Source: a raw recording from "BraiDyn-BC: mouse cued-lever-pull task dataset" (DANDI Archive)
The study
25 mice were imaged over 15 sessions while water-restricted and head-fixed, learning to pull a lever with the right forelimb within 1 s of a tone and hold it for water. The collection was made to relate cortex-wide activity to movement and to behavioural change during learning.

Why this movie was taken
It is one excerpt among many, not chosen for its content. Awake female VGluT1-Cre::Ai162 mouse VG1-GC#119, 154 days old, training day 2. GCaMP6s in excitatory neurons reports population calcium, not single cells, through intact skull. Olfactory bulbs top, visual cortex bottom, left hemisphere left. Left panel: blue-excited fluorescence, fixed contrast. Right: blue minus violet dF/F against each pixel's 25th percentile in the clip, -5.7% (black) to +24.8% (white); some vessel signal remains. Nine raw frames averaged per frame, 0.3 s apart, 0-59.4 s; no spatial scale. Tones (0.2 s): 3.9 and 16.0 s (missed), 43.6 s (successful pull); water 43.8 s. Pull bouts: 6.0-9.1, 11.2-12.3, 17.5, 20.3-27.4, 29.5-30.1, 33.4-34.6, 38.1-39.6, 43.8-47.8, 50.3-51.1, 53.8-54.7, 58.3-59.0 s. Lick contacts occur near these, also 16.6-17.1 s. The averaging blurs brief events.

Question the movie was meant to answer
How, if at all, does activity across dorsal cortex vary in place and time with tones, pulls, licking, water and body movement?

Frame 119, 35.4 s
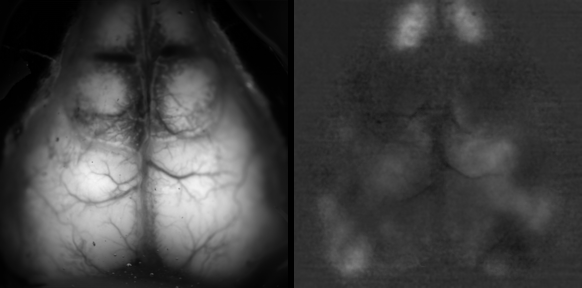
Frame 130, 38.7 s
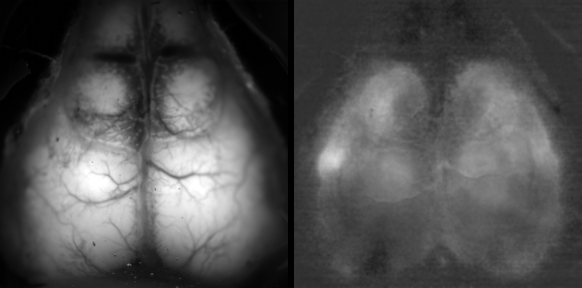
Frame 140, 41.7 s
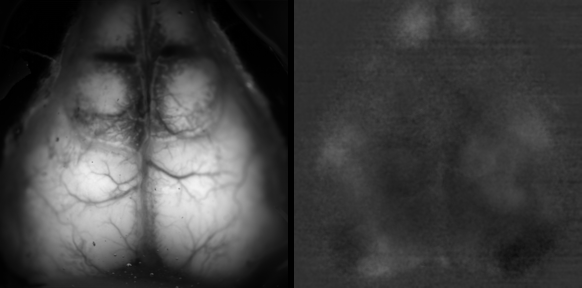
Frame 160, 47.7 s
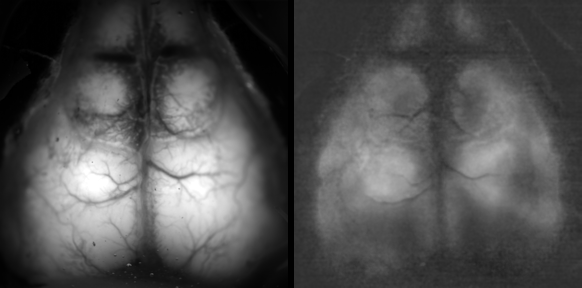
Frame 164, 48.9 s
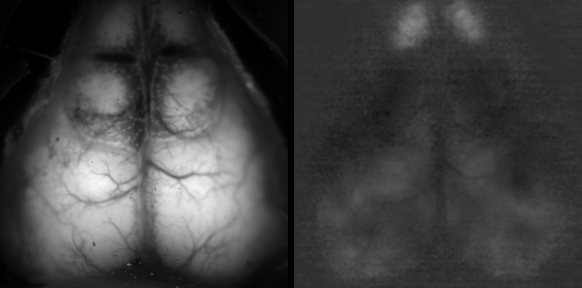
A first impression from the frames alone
A right-hemisphere limb and posterolateral band outlasts the pull network, although the right forelimb does the task. After frontal cortex quiets, right limb cortex and an oblique posterolateral band remain raised at 35.4, 40.5, 52.5 and 55.5 s while left limb cortex is weaker. At 40.5 and 55.5 s the posterolateral part is prominent, so the tail is more than slow fading of the forelimb patch. A similar band is already present at 1.5 s, before any recorded pull, so it is not specific to lever release. Known anatomy: right somatosensory cortex mainly serves the left body. Inference: left-limb bracing or trunk posture may be represented as a separate late phase. The right bias is absent at 48.9 s, after the rewarded pull.

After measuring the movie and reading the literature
Right-sided cortex lingers slightly after pulls, unrepeated
In this one-minute clip, activity in a band beside the right limb-sensing cortex exceeded its usual left-right balance after 8 of 10 lever releases, but the bias was small, sometimes reversed, and was not repeated as a full pattern in any of five other movies.

The tests that would settle this idea could not be run: there was no paw or trunk video, no left-paw force, no raw violet channel and no whole-session average. The repeat test that could be run came out against it: none of five other movies shows the full pattern.

What is seen is a small right excess in one minute of one mouse. At the four late frames the reader named, the right limb patch and the band behind it exceed the left by about 1-3.5% dF/F. Across all ten lever releases, the inner band's right-left difference is above its clip average in 8 of 10 (p=0.026) and the limb's in 8 of 10 (p=0.016); the outer band's is not significant (6 of 10, p=0.33). These p values are uncorrected, and the limb result weakens to 0.06-0.08 in neighbouring time windows.

Processing could explain part of it. In blue light alone the band bias remains (7 of 10, p=0.042), but the limb bias does not (p=0.13), and the blood-flow subtraction enlarges both. Mirror axis, clipping and baseline choice do not account for it. Averaging blurs timing to 0.3 s, so no left-right delay is claimed. A one-minute excerpt holds only ten releases, so chance stays possible.

The reader's precedent fails in part: at 1.5-2.4 s the limb patch is stronger on the left. After the rewarded pull, at 47.7-48.9 s, the inner band is also stronger on the left. The tail is indeed more than the limb patch fading, since the band gains on limb cortex after release, but this happens in 7 of 10 releases on both sides. Limb cortex outlasts frontal cortex in 7 of 10 releases here on each side, and in only 34 (right) and 35 (left) of 55 over six movies.

Limb activity on both sides follows body movement in 6 of 6 movies, more closely than frontal cortex in 5 of 6. In this clip limb asymmetry also rises with movement (rho 0.41), which favours a left-body signal, but no other movie shows that. Band asymmetry does not track movement (0.08), so its cause is open.

The source paper reports limb somatosensory cortex staying slightly raised while MOs recovers. Area A beside trunk S1 represents posture, and limb S1 separates moving from rest with individual laterality. What remains new is a small right excess in one clip. A bilateral movement-coupled response with variable imbalance is most likely (about 0.65, inference); a distinct left-body phase is untested.

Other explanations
1. Left-paw bracing or left trunk posture as a distinct late phase: about 0.12. For: contralateral anatomy, immobile left pawrest, band bias 8/10 and present in blue. Against: the limb-to-band shift is as common on the left (7/10 vs 7/10; z version 8 vs 7); band residual after same-side limb is positive 7/10 on both sides; 4/12 on day 15; in the source paper left-forepaw position barely follows the lever in successful trials (0.05), though isometric force would not show there.
2. Haemodynamic or optical asymmetry as the main cause: about 0.13, higher for the limb patch. For: limb bias not significant in blue alone; estimated violet difference deepens. Against: band significant in blue alone, similar limb baseline brightness (23250 vs 23732), sign reversals.
3. Chance in one 10-release excerpt: about 0.07. For: uncorrected p near 0.02-0.04, no repeat. Against: stable across windows for the band.
4. Slow GCaMP6s decay alone: about 0.03. For: R and L r=0.97 (limb). Against: at 40.5 and 55.5 s band nearly equals limb (6.8 vs 8.0; 5.6 vs 5.7), while in those pulls it was 7.2 vs 11.2 and 7.8 vs 10.9. But this change of pattern is bilateral, so it does not support a right-only phase.

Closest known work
Nearest opened: PMC12307678, same task and dataset, limb somatosensory signal outlasting MOs; what is left as new is only the small right excess in the limb and adjacent band after release, in one clip. PMC13537763 (opened, passages): mouse area A, next to trunk S1, represents posture, with post-choice sequences; likely overlapping territory (no atlas alignment here), but two-photon, different task, no left-right bias after release in the passages read. PMC10986998 (opened, passages): forelimb/hindlimb S1 best separates moving from rest, with hemispheric laterality attributed to individual differences; running mice. PMC9671502 (opened, passages): self-initiated lever pulls, left paw tracked; pre-movement activity. PMC10097678 (opened, passages): passive forelimb displacement activates contralateral forelimb S1 and M1. PMC8387156 (not opened, abstract only): sequential left-right presses.

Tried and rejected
Mirror-axis error: 140-148 px leaves limb and inner band unchanged. Clipping: <0.4% of pixels. Per-pixel 25th-percentile baseline: an offset cannot create the release-locked change, and scale is handled by SD normalisation (band p=0.032, limb 0.016). Nine-frame averaging blurs times to 0.3 s, so no R/L delay is claimed (lag 0.03-0.06 s). Outer band release-locked: rejected (p=0.33). Right-only shift from limb to band: rejected (7/10 both sides). Band laterality driven by gross movement: rejected here (rho 0.08). Trait of mouse or task: not supported. Not run because data are unavailable: atlas alignment, video, force, raw violet, whole-session averages.

